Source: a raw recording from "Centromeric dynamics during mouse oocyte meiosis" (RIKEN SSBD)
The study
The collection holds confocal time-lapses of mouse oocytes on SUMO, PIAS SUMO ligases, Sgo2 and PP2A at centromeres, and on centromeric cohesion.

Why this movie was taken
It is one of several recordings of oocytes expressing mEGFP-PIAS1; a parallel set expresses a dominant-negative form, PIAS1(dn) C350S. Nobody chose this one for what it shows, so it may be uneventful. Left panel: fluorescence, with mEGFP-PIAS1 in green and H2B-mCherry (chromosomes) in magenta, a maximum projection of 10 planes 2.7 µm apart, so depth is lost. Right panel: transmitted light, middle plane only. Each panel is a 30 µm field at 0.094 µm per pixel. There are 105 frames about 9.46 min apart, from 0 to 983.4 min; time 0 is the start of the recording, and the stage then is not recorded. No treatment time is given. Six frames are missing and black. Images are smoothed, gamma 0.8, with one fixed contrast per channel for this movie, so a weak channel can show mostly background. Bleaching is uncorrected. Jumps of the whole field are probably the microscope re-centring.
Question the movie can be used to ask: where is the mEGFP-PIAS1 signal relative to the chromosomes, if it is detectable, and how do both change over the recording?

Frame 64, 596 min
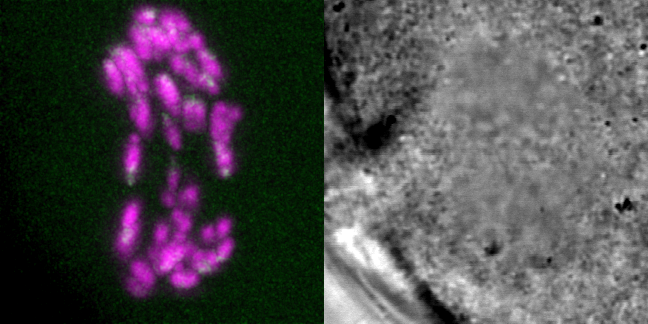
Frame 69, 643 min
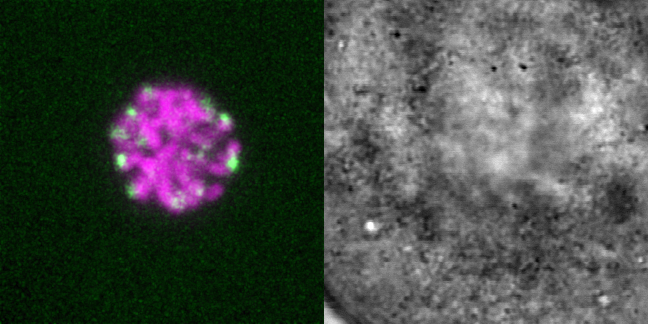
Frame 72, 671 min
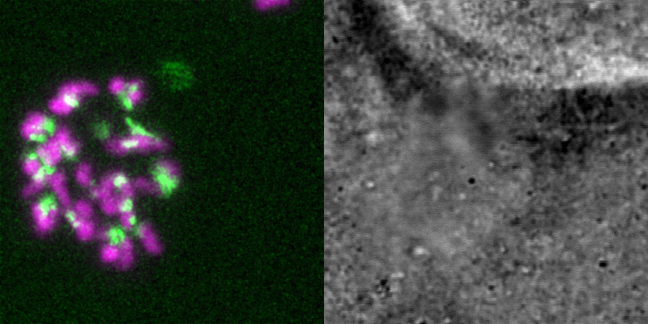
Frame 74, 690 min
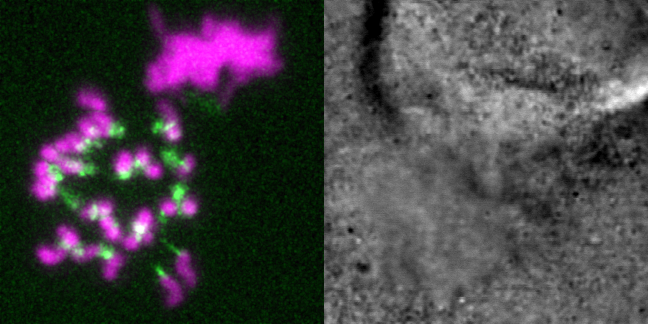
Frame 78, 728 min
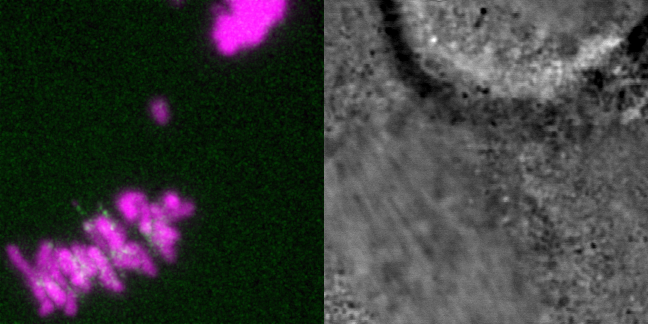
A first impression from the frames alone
PIAS1 forms threads and fans that extend beyond H2B, including a thread between two separated chromatin bodies. Frames: at 671 min a filament and a fan extend past H2B. At 690 min two neighbouring rods each carry a PIAS1 thread, and at 700 min a thread several micrometres long runs between two H2B bodies beside the plate, with a fainter streak running farther along the spindle direction. H2B is not detectable in these threads. Knowledge: ultrafine DNA bridges at centromeres can lack detectable histone, and topoisomerase II is a known centromeric SUMO target in other systems. Inference: PIAS1 may mark stretched or entangled pericentromeric DNA between sisters, or a chromatin-free, microtubule-associated assembly caused by overexpression.

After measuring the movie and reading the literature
PIAS1 forms brief threads entering meiosis II
In mouse eggs starting the second meiotic division, the tagged SUMO-attaching enzyme PIAS1 briefly extends past the main chromosome bodies as short threads; three of the five examined in this egg also carry a little chromosome protein, but an automatic search did not confirm that as a general rule, and what the threads are made of is untested.

The tests that would identify these threads cannot be run here: there are no raw planes and no DNA, centromere, PICH or tubulin label. One test that could be run went against my reading. An automated search of the burst frames in three oocytes found a matching H2B ridge in 0 of 27 PIAS1 segments. It mostly sampled segments against bright chromatin and returned nothing on the free thread at frame 74, so it is insensitive; still, H2B in threads cannot be stated as a rule.

What is seen is narrower. After the first division a mouse oocyte goes straight into meiosis II, keeping sister chromatids joined at centromeres while a new spindle forms. Here PIAS1 is not visible above background on meiosis I chromosomes, appears at anaphase I (frame 63) and peaks as dyads spread (frames 72-74). At that peak PIAS1 extends past H2B: 7-14% of green area at frames 71-75, against 0-2% at frames 64-70 and 0-1% at frames 77-79, with part of frames 71-73 due to a separate disc. The search found segments there and none in 11 sampled frames of oocytes in meiosis I. Two of two other wild-type oocytes reaching meiosis II show it more weakly, L16 mostly as clumps. The two dominant-negative oocytes stayed in meiosis I and are no control.

The reader said H2B is undetectable in the threads. With lines placed on green alone, three of five L8 threads have a clear red ridge, as does one L13 spur at the metaphase plate. The frame-75 streak is marginal, the frame-75 link is unresolved, and the distal part of the frame-72 filament shows none. Two of the three lie close to chromatin and might be tapered edges; frame-74 thread A is the cleanest. Green light leaking into red is not supported.

I favour thin, extended centromeric chromatin coated by PIAS1, at about even odds. Spindle force as the cause is inference: the threads look roughly parallel to fibres at frame 75 by eye, but the orientation measure failed. Histone-free bridges, a microtubule-bound assembly and overexpression remain open. A maximum projection of planes 2.7 µm apart could itself produce a link or fan from separate bodies, less easily the free lines at frame 74.

The nearest paper opened, PMC12436617, cites Ding et al. 2018, the likely source, for SUMO and PIAS being needed for pericentromeric cohesin after anaphase I. The enrichment is probably theirs; the source could not be read, and threads were not found in the limited set searched.

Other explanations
1. Histone-free ultrafine DNA bridges (about 15%): fits the f75 link and the missing red in automated segments; the known threads lack detectable histone (PMC3338505), unlike f74 A; no bridge is followed between proven sisters.
2. Chromatin-free assembly on microtubules (about 15%): the H2B-free disc shows PIAS1 can gather off chromatin, and the faint streak runs near the visible fibres at f75 by eye; no tubulin label, and general spindle fibres are not marked.
3. Projection overlap or movement during the stack (about 12%): planes are 2.7 µm apart, so a link or fan can be made from separate bodies at different depths; narrow lines with a free end at f74 are harder to make this way.
4. Overexpression spreading the fusion over normal centromeric chromatin (about 8% as the whole cause): expression was not measured and contrast is set per movie.

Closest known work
Nearest opened: PMC12436617 (passages): cites Ding et al. 2018 for SUMO and PIAS being required for pericentromeric cohesin after anaphase I. Same protein family, stage and place; left as possibly new are PIAS1 threads past H2B.
Ding et al. 2018: likely source, not available.
PMC3338505 (opened, passages): PICH/BLM centromeric threads without detectable histone in anaphase cultured cells; similar shape, different phase.
PMC12373852 (opened, passages): BLM/RPA threads at metaphase centromeres and pre-anaphase bridges in perturbed somatic cells; no PIAS1 in passages read.
PMC11806350 (opened, passages): PICH interacts with SUMOylated chromosomal proteins; a mechanism lead.
PMC4207608 (abstract only): heterochromatic threads between homologues in Drosophila prometaphase I.
PMC5222697 (abstract only): PIAS/GEI-17 in the C. elegans oocyte ring complex.
PMC2944790 (opened by keyword, no match): ATRX at pericentric heterochromatin in mouse oocytes.

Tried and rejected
Automated ridge search as proof of H2B in threads: came out 0 of 27, reported as contrary and insensitive. Whole outside-H2B area as threads: rejected, since L8 f71-72, L13 f54-56 and L16 f66-67 contain an H2B-free disc, possibly a midzone or midbody remnant. Transmitted-light fibre angle: coherence 0.04-0.21, not usable. Bleed-through: not supported by the disc control. Fixed column artefact for the streak: rejected. Dominant-negative movies as negative control: wrong stage. L10 tip dots: too noisy. First-pass statement of four of six lines with red: withdrawn, because it relied on hand placement and counted the streak.

